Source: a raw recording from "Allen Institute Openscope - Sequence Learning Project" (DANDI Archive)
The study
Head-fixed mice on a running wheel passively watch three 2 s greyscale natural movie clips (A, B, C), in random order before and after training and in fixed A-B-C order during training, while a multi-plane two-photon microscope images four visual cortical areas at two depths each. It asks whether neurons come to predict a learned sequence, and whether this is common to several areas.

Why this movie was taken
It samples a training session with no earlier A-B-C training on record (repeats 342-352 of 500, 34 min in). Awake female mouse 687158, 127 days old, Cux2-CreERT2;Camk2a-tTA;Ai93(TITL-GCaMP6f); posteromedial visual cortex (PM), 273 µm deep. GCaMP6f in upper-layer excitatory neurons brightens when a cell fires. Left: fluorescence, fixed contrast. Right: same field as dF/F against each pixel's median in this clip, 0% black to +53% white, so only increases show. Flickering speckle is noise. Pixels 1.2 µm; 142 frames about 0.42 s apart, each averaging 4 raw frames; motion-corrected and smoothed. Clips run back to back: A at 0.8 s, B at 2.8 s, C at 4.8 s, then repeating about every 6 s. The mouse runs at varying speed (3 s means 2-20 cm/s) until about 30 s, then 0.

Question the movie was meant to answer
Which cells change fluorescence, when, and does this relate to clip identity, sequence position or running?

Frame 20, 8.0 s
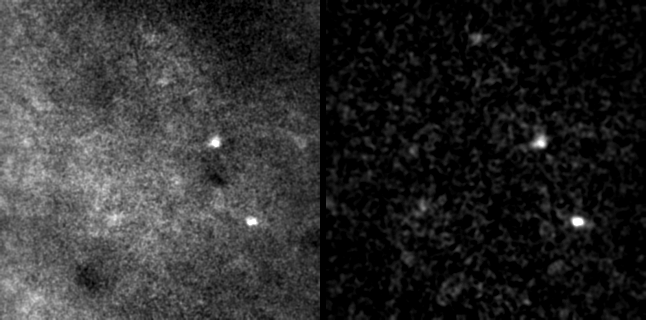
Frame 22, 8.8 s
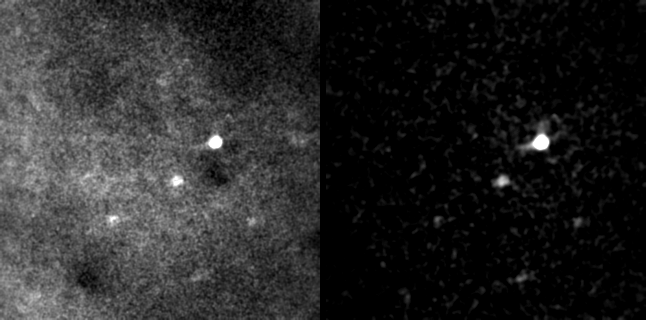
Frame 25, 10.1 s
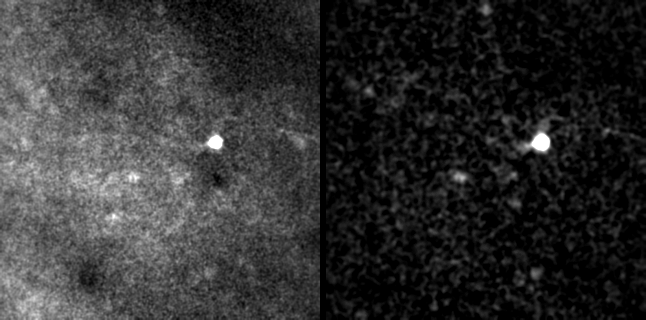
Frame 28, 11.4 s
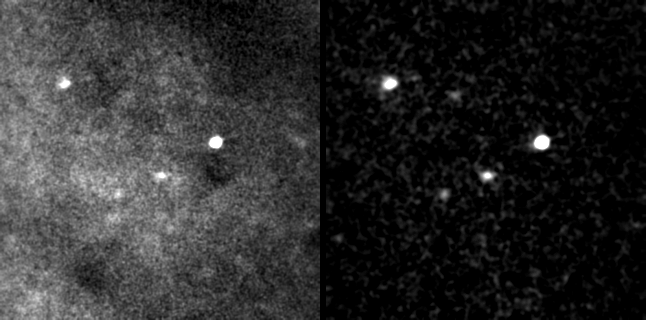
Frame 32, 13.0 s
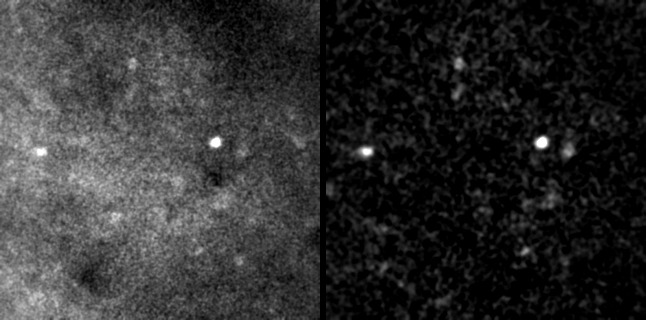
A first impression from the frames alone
One neuron twice carries a many-second calcium plateau, each time starting as running wanes. Seen: the cell jumps at 8.0 s and stays above the display limit for about 7 s, reaching its median only near 21 s. It bursts again from 29.4 s and is lost in noise by 37.4 s. The second plateau is shorter, and the two bursts begin in different clips (A, then C). Known: GCaMP6f normally clears in about a second. Inference: firing tapers slowly after a slowing-related trigger, or this cell handles calcium abnormally. Two events cannot establish a link to deceleration.

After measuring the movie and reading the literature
Neuron's short bursts fade slowly, not plateaus
One visual cortex neuron flared four times in three one-minute recordings from the same mouse, and each time its fine branches went dark within seconds while its cell body took about eight to thirteen seconds to fade, so the apparent plateau is largely a clipped display of a slow decay; whether slowing down triggers it is undecided.

Three tests this claim needs could not be run: spike recording, an unclipped raw trace, and whole-session alignment to running and pupil. One test came out partly against me. Of four onsets in three movies of this mouse, three fall beside a drop in running speed; shifting the onsets at random gives P=0.027, uncorrected and including the two events that prompted the idea. Limited to running bins it is 0.105, and the fourth onset is at rest. Slowing as trigger is therefore undecided, not refuted.

The two events in the main movie are real: jumps at 8.0 and 29.4 s and a return to baseline by about 21 and 38 s, without motion or duplicate frames. The plateau is not. The display ceiling flattens the top; unclipped pixels show about two seconds of high signal, or one peak, then decay. Peak size is unknown because my correction failed at heavier clipping, and the same failure could lengthen fitted decays.

The useful evidence is in the dendrites. In 4 of 4 events they drop below detection 7-10 s before the soma. Pixels were chosen from a different event in two of the four. In rec_16015248 the branches are vivid for about two seconds, then vanish while the soma glows on. The best reading is a burst of 1-3 s and slow somatic clearance, at about 70%. Against it, a small positive dendrite tail remains in 3 of 4 events, and bumps during decay, one matched in the dendrites, point to some later spikes. Firing that tapers keeps about 20%.

The decay is slow for this field: 4 of 4 events reach tau 1.63 s or more, against 4 of 180 events above that in other cells. Heavily clipped events are slower anyway, and a second cell is slower still, so abnormal handling in this cell is possible but not shown. The reader's second alternative is thus partly supported.

Could processing have made it? Clipping made the flat top. Averaging four frames blurs 0.4 s and smoothing spreads soma light outward, which would add to, not remove, dendrite signal in the tail; neither makes a ten-second decay. A decay of 0.73 s, the median elsewhere, would fall from the estimated peak to near baseline in 2.5 s. A one-minute excerpt limits the events to four.

Nearest known work is PMC6974354: somatic events are slower than dendritic ones in V1 layer 5. What is left is one upper-layer PM cell with an unusually long tail. The claim covers this neuron only.

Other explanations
1. Firing that tapers over many seconds as the main cause of the tail: about 20%. For: bumps, slower event 1, non-zero dendrite tail in 3 of 4. Against: early dendrite fall in 4 of 4; in the tail dendrites carry 12±5 vs 43, 16±7 vs 51 and 16±7 vs 228 expected if proportional to soma. Proportionality is an assumption: GCaMP is nonlinear and sparse spikes propagate weakly into dendrites.
2. Unusual calcium handling or indicator load in this cell, as a contributor (not exclusive): about 35%. For: the tau ranking above. Against: dendrites of the same cell clear fast; a second cell (top right) has tau 3.4 s, so it is not unique; clipping bias.
3. Slowing as trigger, separate question: about 15%. For: 3 of 4 onsets beside a drop; circular shift of onsets gives P=0.027, uncorrected and including the two events that suggested the idea. Against: restricting to running bins, the three running onsets have probability 0.105; the fourth onset is at rest; 3 s bins cannot give order. Cannot tell. My first version understated this.
4. Clip identity: under 5%; onsets about 0.6-1.2 s into A or C, but most A and C repeats in main are silent.
5. Motion, splice: under 1%. Display scaling did produce the flat top.
6. Epileptiform event: under 3%; published ones are brief and widespread (PMC5604087). No population test was run.

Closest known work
PMC6974354 (opened, passages), nearest: V1 layer 5 neurons in awake mice; states that rise and decay of calcium events were slower in soma than in dendrites, and cites buffering differences. Same: soma outlasts dendrite. Differs: layer 5 apical dendrites, mainly GCaMP6s. Left as new: one upper-layer PM cell, 4 events, somatic tail of about 8-13 s.
PMC8060029 (opened, passages): spike calibration in this mouse line, 1-5 spike events; longer bursts excluded.
PMC7459331 (opened, passages): sparse layer 2/3 auditory neurons with prolonged high-rate bursts, but reliable and sound-locked.
PMC5138832 (opened, passages): GCaMP6f slows reported decay (HEK cells 9.4 vs 2.3 s with a faster probe).
PMC2262942 (opened, passages): GCaMP2 spike-train kinetics; background.
PMC5604087 (opened, passages): epileptiform events in GCaMP6 lines, 1 of 7 Cux2;Camk2a-tTA;Ai93 mice.
PMC8967903 (not opened, abstract only): running correlations differ in sign across higher visual areas.

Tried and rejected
Peak size from skirt pixels: failed its own test. Core-only tail fits: tau 1.5-4.6 s, R2 0.60-0.82, weak. Ring halo for dendrites: too noisy, replaced by ROIs. Tau versus event size: weak in this mouse's movies (rho 0.16-0.33; P 0.24, 0.006, 0.06), so size alone does not explain the slow decay. Two other cells active near the rec_16015248 event: too few events to test. Not runnable: whole-session alignment to running and pupil, spike recording, unclipped raw trace.

